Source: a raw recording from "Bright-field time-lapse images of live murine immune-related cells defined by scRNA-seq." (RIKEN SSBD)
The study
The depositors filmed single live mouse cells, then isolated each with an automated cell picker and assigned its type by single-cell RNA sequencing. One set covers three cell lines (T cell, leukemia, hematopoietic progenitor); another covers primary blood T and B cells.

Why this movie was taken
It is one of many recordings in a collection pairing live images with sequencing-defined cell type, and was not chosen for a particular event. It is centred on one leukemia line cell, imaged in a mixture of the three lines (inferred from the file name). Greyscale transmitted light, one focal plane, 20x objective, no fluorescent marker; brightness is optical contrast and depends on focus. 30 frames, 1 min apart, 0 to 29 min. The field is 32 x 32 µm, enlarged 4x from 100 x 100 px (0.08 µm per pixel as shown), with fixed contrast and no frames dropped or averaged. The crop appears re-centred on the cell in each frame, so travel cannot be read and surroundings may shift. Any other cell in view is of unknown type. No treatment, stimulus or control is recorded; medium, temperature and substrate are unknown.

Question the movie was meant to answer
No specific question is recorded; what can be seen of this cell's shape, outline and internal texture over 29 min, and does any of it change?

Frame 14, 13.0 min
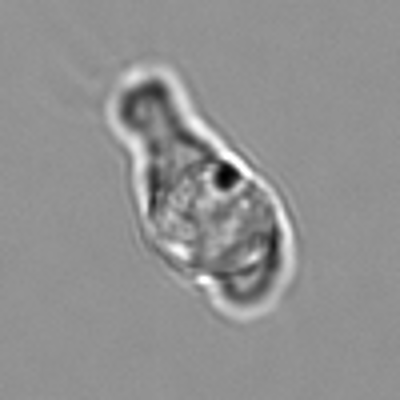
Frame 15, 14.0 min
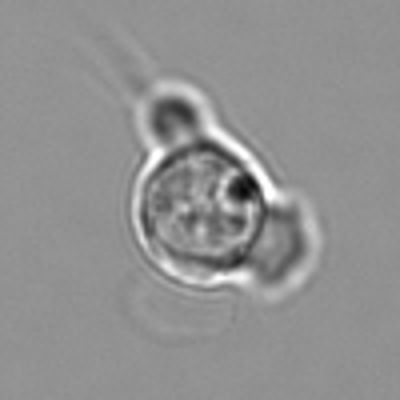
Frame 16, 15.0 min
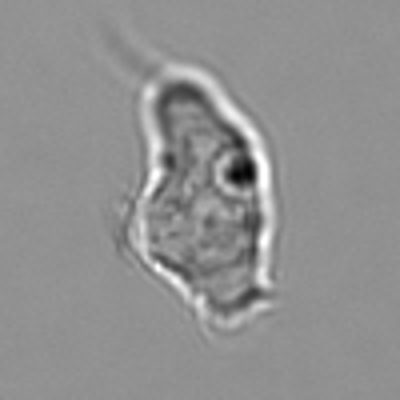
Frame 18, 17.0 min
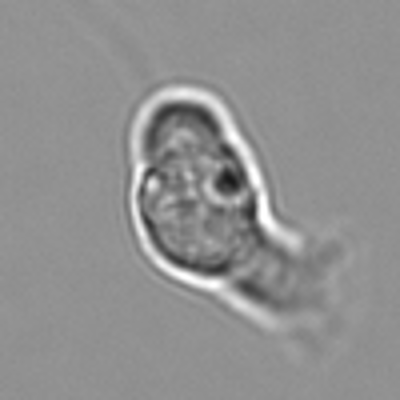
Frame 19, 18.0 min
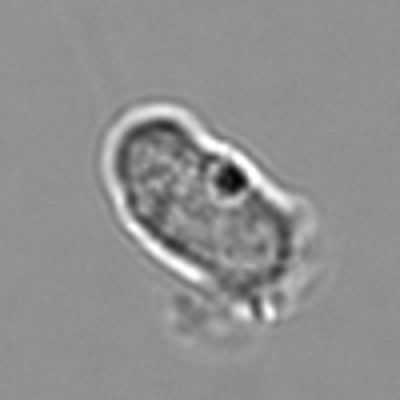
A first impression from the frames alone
A blunt, open rear coincides with the long absence of a broad flat front. From about 15 to 20 min the tail is wide, blunt and filled with granular cytoplasm, and the front in those frames is only a stub, thick lobe, frayed membrane, pleats or crease. Broad clear sheets (0-1, 5, 7, 10-11, 24-25 min) occur when the rear is narrow or knobbed. A sheet returns at 22 min, one frame after the tail is pinched off again. Inference: the cell may switch for several minutes between a contracted-rear, sheet-forming state and a relaxed-rear state without a sheet. Established knowledge makes this plausible, since front protrusion and rear actomyosin are coupled in leukocytes. It is one episode in one cell, and a narrow tail is not sufficient, because blades at 3 and 8 min also have one.

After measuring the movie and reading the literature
Cell's tail swells briefly; front link unproven
Once, for about five minutes, one crawling mouse leukemia cell carried a wide, rounded tail instead of a narrow one and showed no clean flat sheet at its front, but gaps this long arise by chance in so short a film, so a link between the two ends is not shown.

The deciding tests are missing. A front-rear link needs many episodes, blinded scoring and a contractility reading; this film has one cell, one episode and no reporter. The tests that could be run were mixed.

What is seen: the tail widens once. Its inner width, 3-5 um from the rear tip, is 5.1-5.8 um in 5 of 5 frames at 16-20 min and at most 4.6 um in the other 25. Onset is 16, not 15 min. Nearer the tip, at 2-4 um, the separation is not clean, and granularity is only a trend (p = 0.065).

The front alternates between smooth sheets, folds, blades and frayed membrane. By eye, 0 of 5 wide frames has a clean sheet, against 9-10 of 25 narrow-tail frames; chance gives this with probability 0.11-0.14, or 0.06 if two thin rims count. A faint sheet at 14 min had been missed. Clean sheets were already absent at 12-13 min, before the tail opened. At 17 and 18 min there are 47 and 39 um2 of frayed, partly defocused membrane; counting those, p is 0.57-0.70. Thin membrane over 30 um2 occurs in 2 of 5 wide and 12 of 25 other frames.

Width and summed sheet area correlate at about -0.36 (p = 0.03, the floor of this test), but at -0.18 to -0.25 at other tail positions, and minute-to-minute changes do not correlate (-0.01 to -0.05). Using only the largest sheet patch gives -0.10 to -0.15. Some equally empty six-frame window appears in 64-77% of shuffles.

Imaging could contribute. One focal plane cannot separate a wider tail from a thicker or raised one, and the tail halo is brighter in the wide frames (70-80 against 39-63 grey levels). A sheet out of focus may be missed, and events between 1-min frames are lost. No frames were averaged or dropped; re-centring hides travel but should not alter width.

None of five other movies shows the episode and none can test it. One progenitor cell keeps a neck without a broad clear sheet, so a neck is not sufficient.

I infer ordinary front turnover coinciding with one tail filling (about 65%); contractile coupling is a rival (about 20%). The nearest opened paper, PMC13279283, shows front Rac and rear Rho promoting each other by optogenetics; PMC9090490 shows coupled shape oscillations in T cells. What remains new is one spontaneous tail widening in one cell. Its cause and any coupling are untested. The record does not report it, and no source paper was found.

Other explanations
(1) Front-rear coupling through contractility, about 20%. For: timing, negative sign at lag 0, established coupling in leukocytes (PMC13279283). Against: clean sheets absent at 12-13 min first; thin membrane at 17-18 min; no correlation of changes; no myosin readout; 1 episode. The reverse direction, less protrusion then less rear contraction, fits the order slightly better.
(2) Passive cytoplasm redistribution, about 10%. For: projected dense area 197-199 against 192-194 um2, and rho -0.35 with sheet area, though the mask itself trades area between body and sheet. Against: front retraction at 3, 6 and 12 min did not fill the tail.
(3) Focus, tilt or tail height as whole cause, about 5%. For: the front is defocused at 17-18 min, and the peak halo around the wide tail is 70-80 grey levels against 39-63 elsewhere, no overlap, so the tail is thicker, higher or differently focused. Against: inner width rises by about 1.5-2 um (5-6 native pixels).
(4) Altered rear anchorage: trailing threads fade at 18-20 min and reappear at 21-22 min. Untested and not given a separate probability; it could act with any of these.

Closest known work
Nearest: PMC13279283 (opened at matching passages): local Rac activation raises Rho/myosin at the opposite pole and local Rho contraction raises Rac distally, in HL-60 and T cells. Same: front protrusion and rear contraction promote each other. Differs: optogenetics and reporters, not spontaneous tail widening.
PMC9090490 (opened at matching passages): T cells in collagen show run/stop modes and about 100-s biphasic shape oscillations, front-widening with uropod retraction then forward extension; it notes cases where the uropod vanishes. Differs: 3D, primary T cells, periodic.
PMC2808253 (abstract only): nocodazole-treated T cells form neither stable uropod nor lamellipodium. Differs: drug.
PMC7380942 (abstract only): RhoA/Rac1 waves coordinate leading and trailing edges. Differs: biochemical activity.
Left as new: only one spontaneous 5-min tail widening in one leukemia-line cell; no new relation is shown.

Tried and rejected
First width measure: its tip fell on the trailing threads at 15-16 min, giving rho -0.25 to +0.14; replaced by a thread-free outline. Halo as the cause of the width: inner width still rises, though the halo is brighter in the wide tail. My first inner-width correlation (-0.10 to -0.15) had also changed the sheet measure; with summed sheet area it is -0.36, so the result depends on how the sheet is measured, and I withdraw the claim that inner width itself weakened it. Sheet detector: finds the visible sheets but also accepts defocused membrane and small halo fragments. Gain 3 views of main and gain 2.5 views of others were over-bright and not used. Tests not possible here: multi-episode lag analysis (one episode), blinded scoring, focus stack, myosin reporter or ROCK/myosin inhibition.

